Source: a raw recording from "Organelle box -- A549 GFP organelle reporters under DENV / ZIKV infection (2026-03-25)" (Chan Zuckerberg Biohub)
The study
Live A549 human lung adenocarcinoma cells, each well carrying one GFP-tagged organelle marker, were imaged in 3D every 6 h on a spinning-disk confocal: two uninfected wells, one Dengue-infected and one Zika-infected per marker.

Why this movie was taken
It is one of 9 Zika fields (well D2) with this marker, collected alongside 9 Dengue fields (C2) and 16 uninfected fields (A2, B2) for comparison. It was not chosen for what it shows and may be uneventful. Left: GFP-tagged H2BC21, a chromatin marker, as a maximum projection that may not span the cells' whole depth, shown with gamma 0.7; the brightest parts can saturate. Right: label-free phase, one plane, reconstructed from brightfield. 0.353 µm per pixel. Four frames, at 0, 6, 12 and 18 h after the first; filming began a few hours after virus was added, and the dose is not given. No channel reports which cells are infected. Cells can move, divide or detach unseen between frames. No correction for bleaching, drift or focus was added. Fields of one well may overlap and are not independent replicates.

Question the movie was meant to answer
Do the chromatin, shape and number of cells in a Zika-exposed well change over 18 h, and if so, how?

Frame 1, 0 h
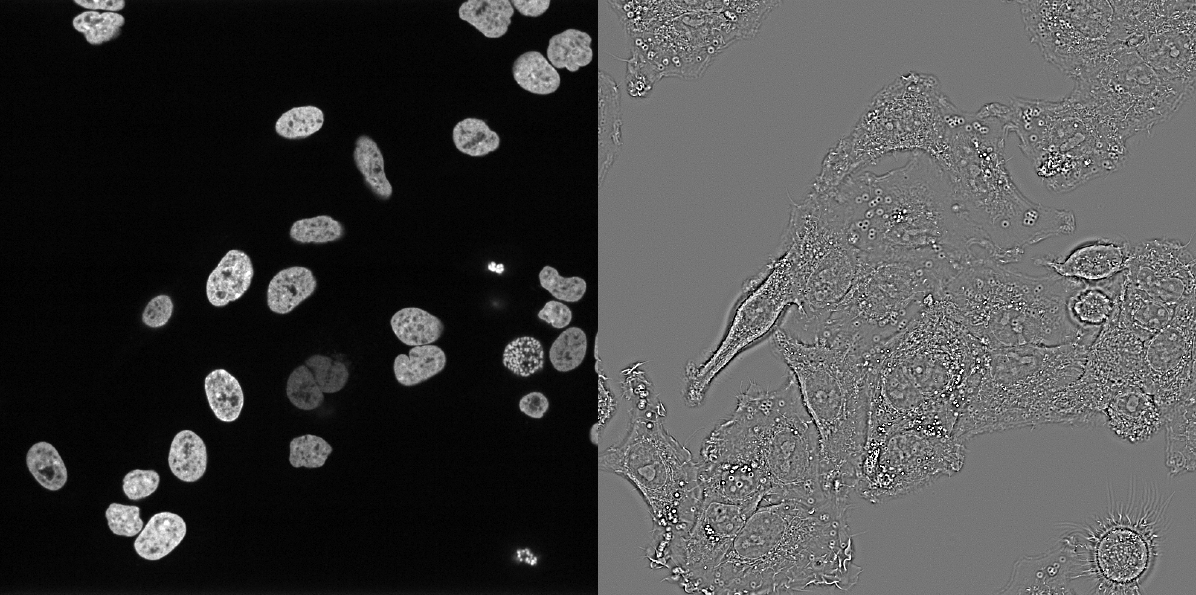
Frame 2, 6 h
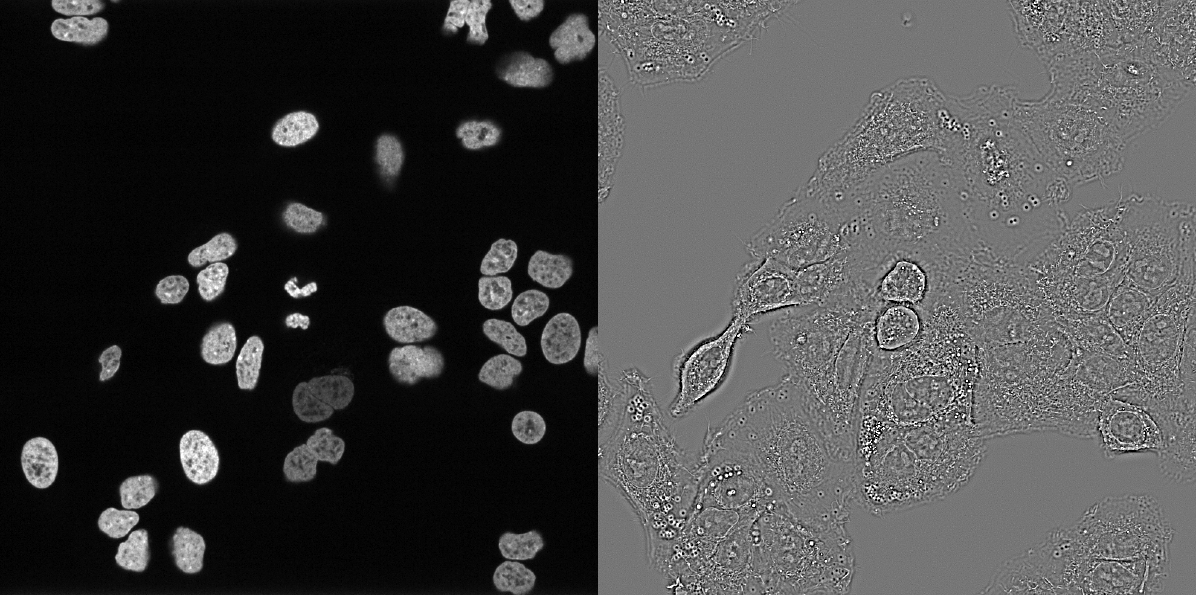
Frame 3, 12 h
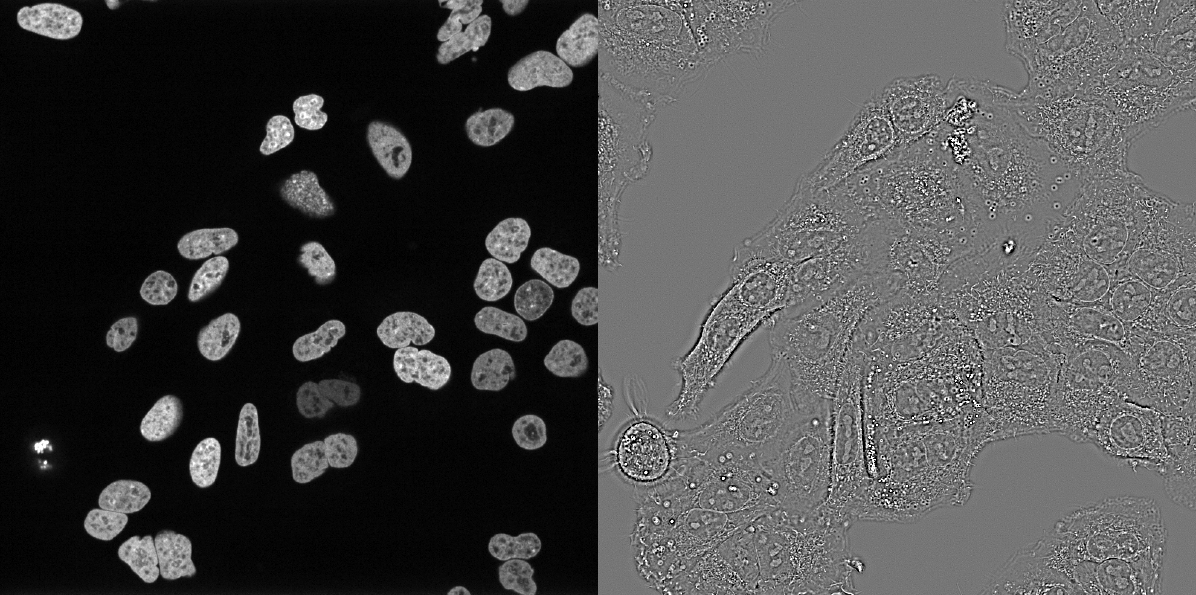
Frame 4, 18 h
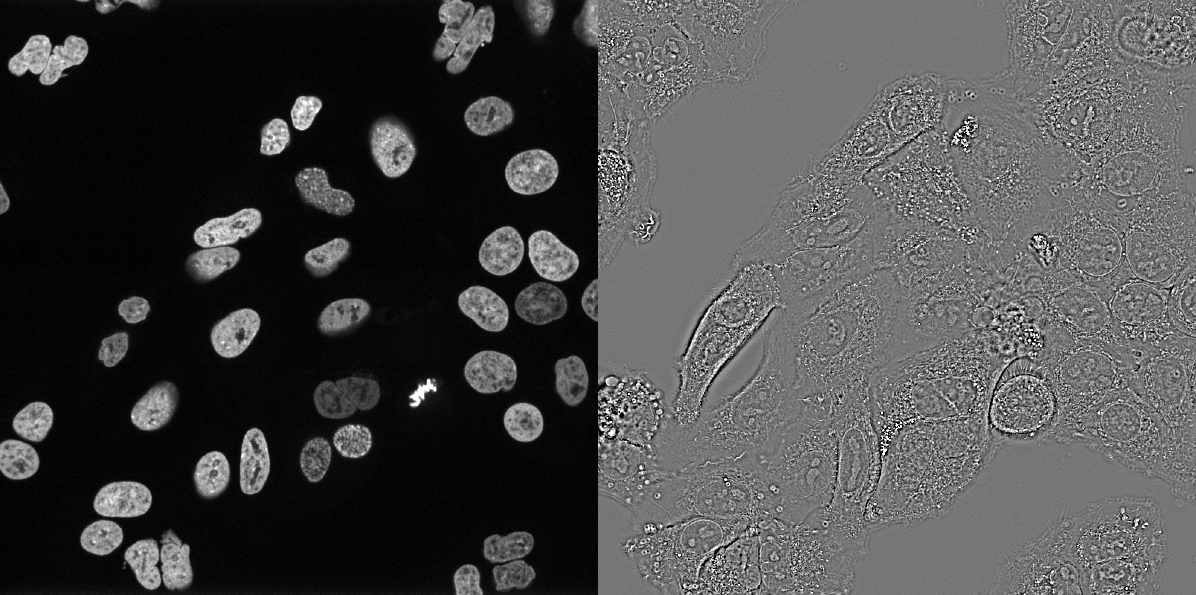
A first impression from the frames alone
Two adjoining nuclei give way to one large mitotic figure and a nearby blebbed mass: merged binucleate mitosis or one death beside one division. The pair stays in contact for 12 h, and at 12 h both nuclei look bright and indented in a similar way, which may suggest they were in the same cycle phase. At 18 h neither remains; there is one unusually large rounded cell with a single chromatin bar, and a granular mass with almost no chromatin signal. A merged mitosis would make a tetraploid-scale plate and probable multipolarity. The alternative is death of one neighbour. The bar does not look obviously double-sized, so the question stays open.

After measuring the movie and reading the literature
One neighbour probably divides; the other probably dies
Two touching nuclei are gone 6 h later, replaced by one ordinary-sized dividing figure and a blebbed mass almost without chromatin; the likelier reading is one cell dividing beside a dying neighbour, but a two-nucleus cell dividing as one is not excluded.

What could settle this is missing. The 3D chromatin sum cannot be made, because the plate is clipped (174 pixels) and the image is a maximum projection. A measured test for a cell border between the two nuclei came out against me: the contact was no darker than random nearby paths (fractions 0.49, 0.16 and 0.27), while 4 of 5 control pairs scored 0.03-0.09.

The observation itself is real, once. Two touching nuclei persist for 12 h. Six hours later neither is at the site; there is one chromatin bar in a rounded cell and, just above it, a blebbed mass almost without H2B signal.

I still favour two neighbouring cells with different fates, at about 0.68. By eye, a dark phase line runs right of the contact at 0 h and a beaded line separates the nuclei at 6 h. Granules lie above the upper nucleus and below the lower one. Integrated signal is alike at 0 h (614 and 635) but 682 and 946 at 12 h, as if the lower nucleus alone were nearing division. Focus confounds this: another nucleus more than doubled over the same interval, and small-disc medians in the pair differ only 1.14-fold. The mass lies on the upper nucleus's former site; the bar lies about 24 pixels below the lower nucleus's.

The bar is not an outlier: 280 pixels, against 190-402 for seven single plates in other fields, 3 of which are larger. The rounded cell is the largest of three fitted here, but an uninfected mitotic cell is as large. Neither fact excludes doubled ploidy, since label level varies.

The weakest link is the dead cell's missing chromatin. It may have lifted out of the projected depth, been lost or degraded; that is inference. Merged mitosis of a binucleate cell with unrelated debris stays at 0.15. A mass from another cell is 0.13, because neighbouring nuclei cannot be matched uniquely; the reverse assignment is 0.04.

The sequence was seen in 0 of 5 other movies by eye. No source paper exists. Merged mitosis of binucleate cells is already described with H2B-GFP, and wild-type A549 confluency was unaffected six days after low-dose Zika, so one death should not be assigned to the virus. Cause, infection state and order of events are untested. Division near a death is ordinary in culture (established knowledge), so interest is low.

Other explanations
1. Merged mitosis of one binucleate cell, the mass being unrelated debris: about 0.15. For: both nuclei vanish, one figure remains, the mass lacks chromatin, and no border was measurable. Against: lines by eye, separated granule fields, unequal integrated signal, plate not an outlier. The plate range is not a strong ploidy test, because H2B level and orientation vary and the larger reference plates could themselves be polyploid.
2. Another cell or outside debris made the mass and the upper cell moved, for example to (484,308): about 0.13. Nuclei cannot be matched uniquely across this gap. The simplest assignment loses only the upper nucleus, but if (539,72) became (531,172) a second nucleus was lost.
3. Upper cell divided and lower died: about 0.04; positions disfavour it.
Artefact: projection could hide a dead nucleus above or below, and the single phase plane could miss a border. They could not create the bar or mass. Tracked neighbours and the static dim pair argue against a splice.

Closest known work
Nearest: PMC5355243 (passages opened), H2B-GFP live imaging with FISH tracing bipolar and multipolar mitoses of binucleated HBEC/MeT5A cells. Same marker type and established merged mitosis; differs in cells, asbestos instead of virus, and continuous tracking. Nothing is left as new beyond one unresolved example in another cell line.
PMC7349056 (passages opened): wild-type A549 confluency was not affected 6 days after low-dose Zika, while RIG-I knockouts died at about day 4. Same cell line and virus; dose here unknown.
PMC5303270 (passages opened): Zika gives supernumerary centriolar foci and multipolar spindles in HeLa and CHME-5 by immunofluorescence. Differs: viral marker present; the bar here does not look multipolar.
PMC5180086 (abstract only): Zika, mitotic abnormalities and apoptosis in neural progenitors.
PMC6400930 (abstract only): apoptotic bodies stimulate neighbours to divide; here the order of the death and the division is not resolved.

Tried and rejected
Plate-versus-nuclei GFP sum: rejected as a ploidy test because 174 plate pixels are clipped and the image is a maximum projection. Measured border test: pair not distinguishable from random paths although 4 of 5 positive controls nearly were; its window missed the strongest 0 h segment. Disc-median ratio: weak, the dim pair (presumed, not proven, binucleate) differs by up to about 1.3-fold. Matching nuclei across 6 h: not unique. Rim fitting: poor on several touching or flat cells. Plate range: my first range (190-427 px) wrongly included two plates at other4 frame 1 that look like anaphase/telophase sisters; removed after a check. Tracks c2 and c3 in a check may cross divisions and were not used.

